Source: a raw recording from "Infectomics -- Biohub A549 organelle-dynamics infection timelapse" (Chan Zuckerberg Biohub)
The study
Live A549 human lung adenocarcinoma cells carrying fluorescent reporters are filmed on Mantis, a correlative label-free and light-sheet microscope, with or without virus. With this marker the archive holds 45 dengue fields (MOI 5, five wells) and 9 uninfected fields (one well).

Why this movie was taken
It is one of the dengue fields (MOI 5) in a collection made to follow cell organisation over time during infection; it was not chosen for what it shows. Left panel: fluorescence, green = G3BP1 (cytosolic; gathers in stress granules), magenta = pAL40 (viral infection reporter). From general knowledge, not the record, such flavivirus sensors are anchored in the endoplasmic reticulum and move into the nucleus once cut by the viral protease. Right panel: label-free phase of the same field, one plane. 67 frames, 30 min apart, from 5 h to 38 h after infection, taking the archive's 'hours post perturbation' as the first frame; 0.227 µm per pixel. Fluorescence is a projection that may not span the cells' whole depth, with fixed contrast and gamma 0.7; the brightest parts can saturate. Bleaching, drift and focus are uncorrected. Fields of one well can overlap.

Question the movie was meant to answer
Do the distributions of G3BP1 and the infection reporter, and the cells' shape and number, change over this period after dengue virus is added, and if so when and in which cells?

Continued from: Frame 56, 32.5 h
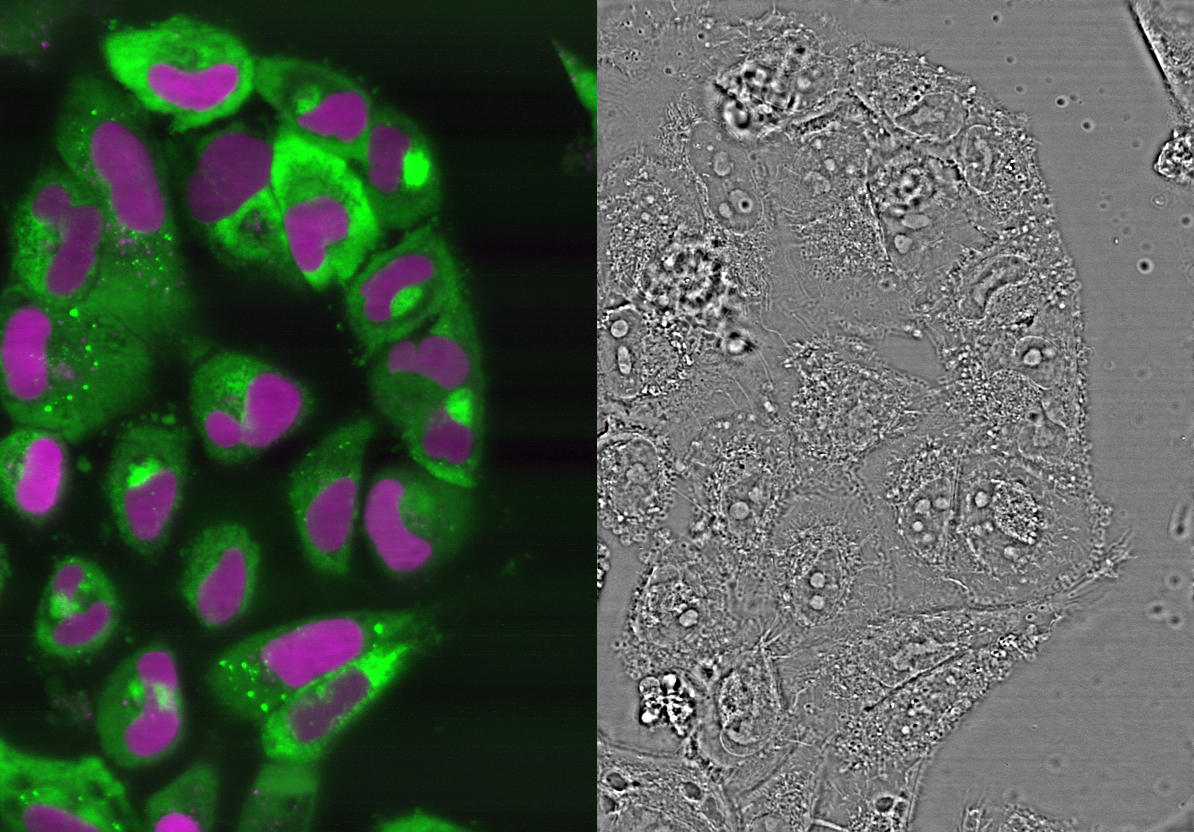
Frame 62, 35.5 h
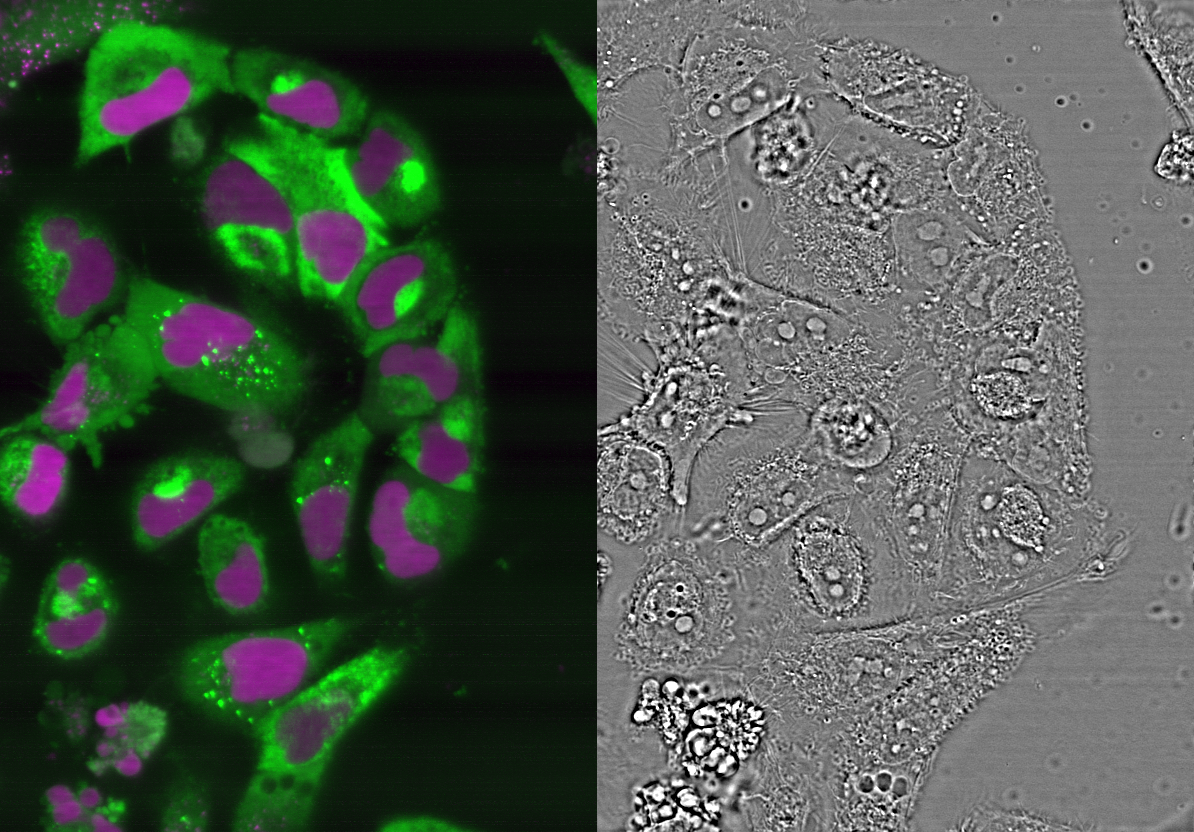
Cell death now outpaces replacement, and the infected cells do not all die in the same way. At the lower left, the strongly reporter-positive cell with the curved nucleus, which had carried G3BP1 bodies near 24 h and again had G3BP1 massed in its nuclear concavity by 32.5 h, collapses between 32.5 and 33.0 h, and pAL40-filled bodies emerge among its blebs by 34.0 h; the cell below it fragments similarly by 35.0–35.5 h. Both resemble apoptosis. Their neighbour with paired nuclear lobes stays alive, with G3BP1 granules around and between its lobes. The central cell with the small nuclear lobe is spread at 33.5 h but shrinks onto retraction fibres by 34.0 h. Its nuclear pAL40 then fades into a dim, uniform balloon by 35.0 h, suggesting lost nuclear and plasma-membrane barriers, perhaps secondary necrosis or another lytic death.

By 35.5 h the flat, granule-bearing cell on the left has abruptly contracted and blebbed around a smaller nucleus, probably starting to die. Its neighbour pulls away alive, with more G3BP1 granules gathered beside its nucleus. The large G3BP1 body on the upper outer edge persists without death, so condensates still do not predict fate. No mitosis is clear.

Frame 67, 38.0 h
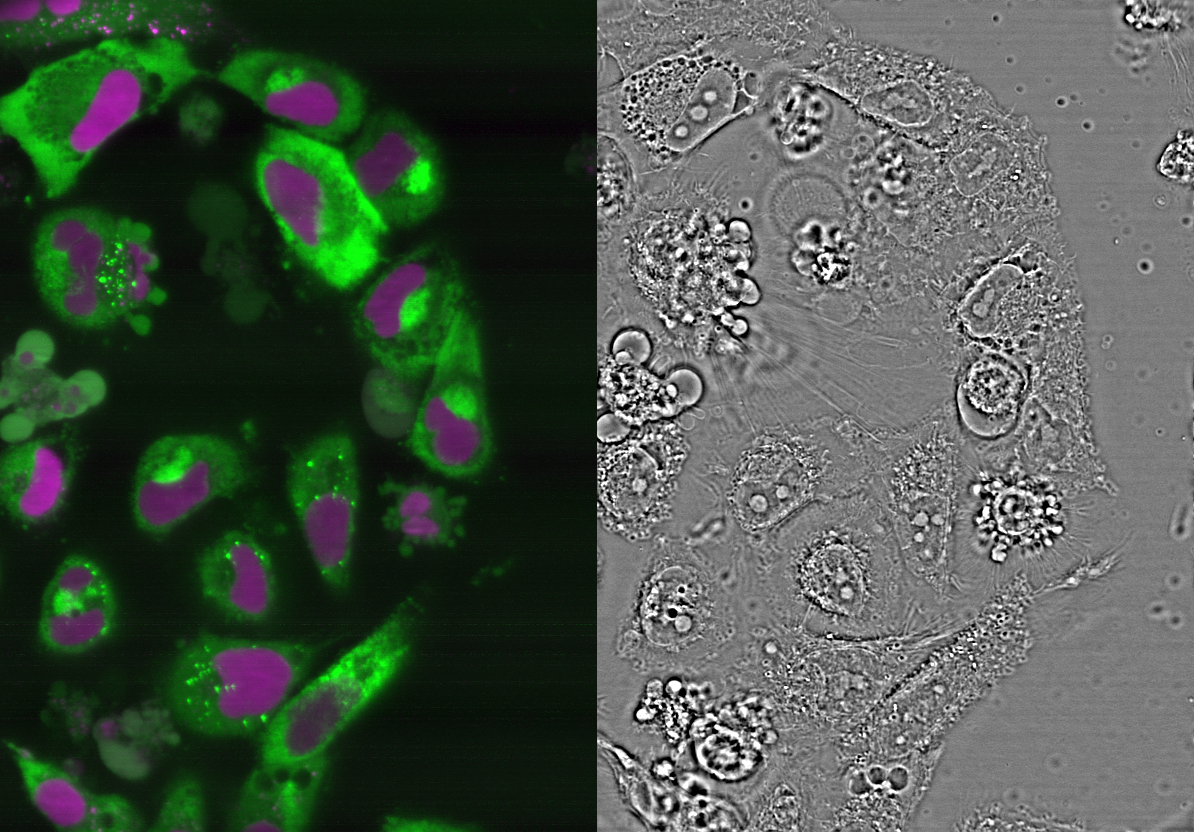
Death of infected cells accelerates at the end of the movie: at least five collapse in 2.5 h, by at least two routes. The flat left cell did die, rounding into a ball by 36.0 h and fragmenting into pAL40-containing bodies by 36.5 h. Its large, smooth blebs at 38.0 h suggest secondary necrosis. The central granule-rich cell and the lobed-nucleus cell at the lower outer margin are spread at 37.5 h but blebbed around broken or compacted nuclei by 38.0 h, resembling apoptosis. The granule-rich cell's lobed-nucleus neighbour has rounded up against it, its nucleus still in one piece, so its fate is open. An outer-chain cell instead dims at 36.0 h and becomes a smooth balloon of mixed pAL40 and G3BP1 by 36.5 h, favouring early barrier loss. The upper cell with a G3BP1 ring blebs by 37.0 h, then leaks by 37.5 h.

G3BP1 granules survive the central cell's collapse, yet other condensate-bearing cells remain alive. The top cell becomes vacuolated at 38.0 h. Replacement has apparently stopped, with no clear mitosis. Protease activity thus preceded widespread death by about a day, but neither reporter predicts each cell's timing.

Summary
These A549 cells go from reporter activation through intermittent stress signalling to death, each on its own schedule. At 5 h, G3BP1 is diffuse in the cytosol and pAL40 sits in perinuclear puncta and, more dimly, on nuclear rims and an ER-like network. From about 8.5 h in one cell and 9.5 to 11 h in many, pAL40 enters interphase nuclei, probably because viral protease cuts it free of ER membranes; by 13.5 h most cells are positive. Its cytoplasmic puncta thin out, but they do so in uninfected fields too.

G3BP1 condenses from 12.5 h, first in scattered cells and eventually in most of those that can be followed, presumably when translation initiation stalls. Condensates last from under an hour to several hours, and some dissolve and re-form, as if stress signalling and its suppression compete. Positive cells keep dividing, with the last clear division near 29 h.

Deaths begin at 22.5 h and accelerate after 31.5 h. Some cells bleb and fragment as in apoptosis; others become smooth balloons in which pAL40 and G3BP1 mix, suggesting early barrier loss. Many cells survive to 38 h, several with G3BP1 massed beside the nucleus.

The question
The movie answers this well for timing. pAL40 becomes nuclear in most cells between 9.5 and 13.5 h (compare 5.0 and 13.5 h): the share of cell area with reporter-filled nuclei rises from about 3–5% before 9 h to 18% at 14 h and a plateau near 24% from 18.5 h. G3BP1 condenses from 12.5 h, and juxtanuclear masses are common by 38.0 h. Shape changes mainly through mitotic rounding, vacuolation and deathly blebbing (25.5 and 38.0 h). Cell number rises by division to about 20 h, then falls late, though migration and drift make counts approximate.

Uninfected fields of the same experiment support a link to infection. In three of them that nuclear share stays below 8% from 11 h on, and granule-like G3BP1 spots are several-fold sparser late on. In the two viewed closely, no juxtanuclear G3BP1 masses and no comparable wave of death appear. A second dengue field shows the same nuclear filling, granules and juxtanuclear masses. All uninfected fields come from one well, and no viral protein stain or protease inhibitor shows which change is direct.

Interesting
First, at 38.0 h several living cells hold a compact G3BP1 mass in the concavity of a curved nucleus, unlike scattered granules. G3BP1 may be gathering near viral replication membranes or the Golgi–centrosome region; thicker cytoplasm alone is less likely, as the uninfected cells viewed lack it. I am fairly sure of the pattern, unsure of its cause. Staining for double-stranded RNA, NS3, eIF3 and Golgi, plus cycloheximide, which dissolves classical granules, would separate these.

Second, most dying cells that can be traced had condensed G3BP1 at some earlier time, sometimes dissolved hours before, yet many survivors carry condensates too, and nuclear pAL40 is shared by both. Condensation may be common to infected cells, with killing set by a separate threshold. My confidence is moderate, from few cells. Tracking every cell across infected and uninfected fields, with PKR knockout, would test it.

Third, death seems to take two routes, fragmentation and smooth ballooning. Ballooning could be lytic death or late apoptosis missed between frames. The shapes are clear, the mechanisms are not. Caspase-3 and membrane-integrity dyes, caspase or MLKL inhibition, and five-minute imaging would decide.

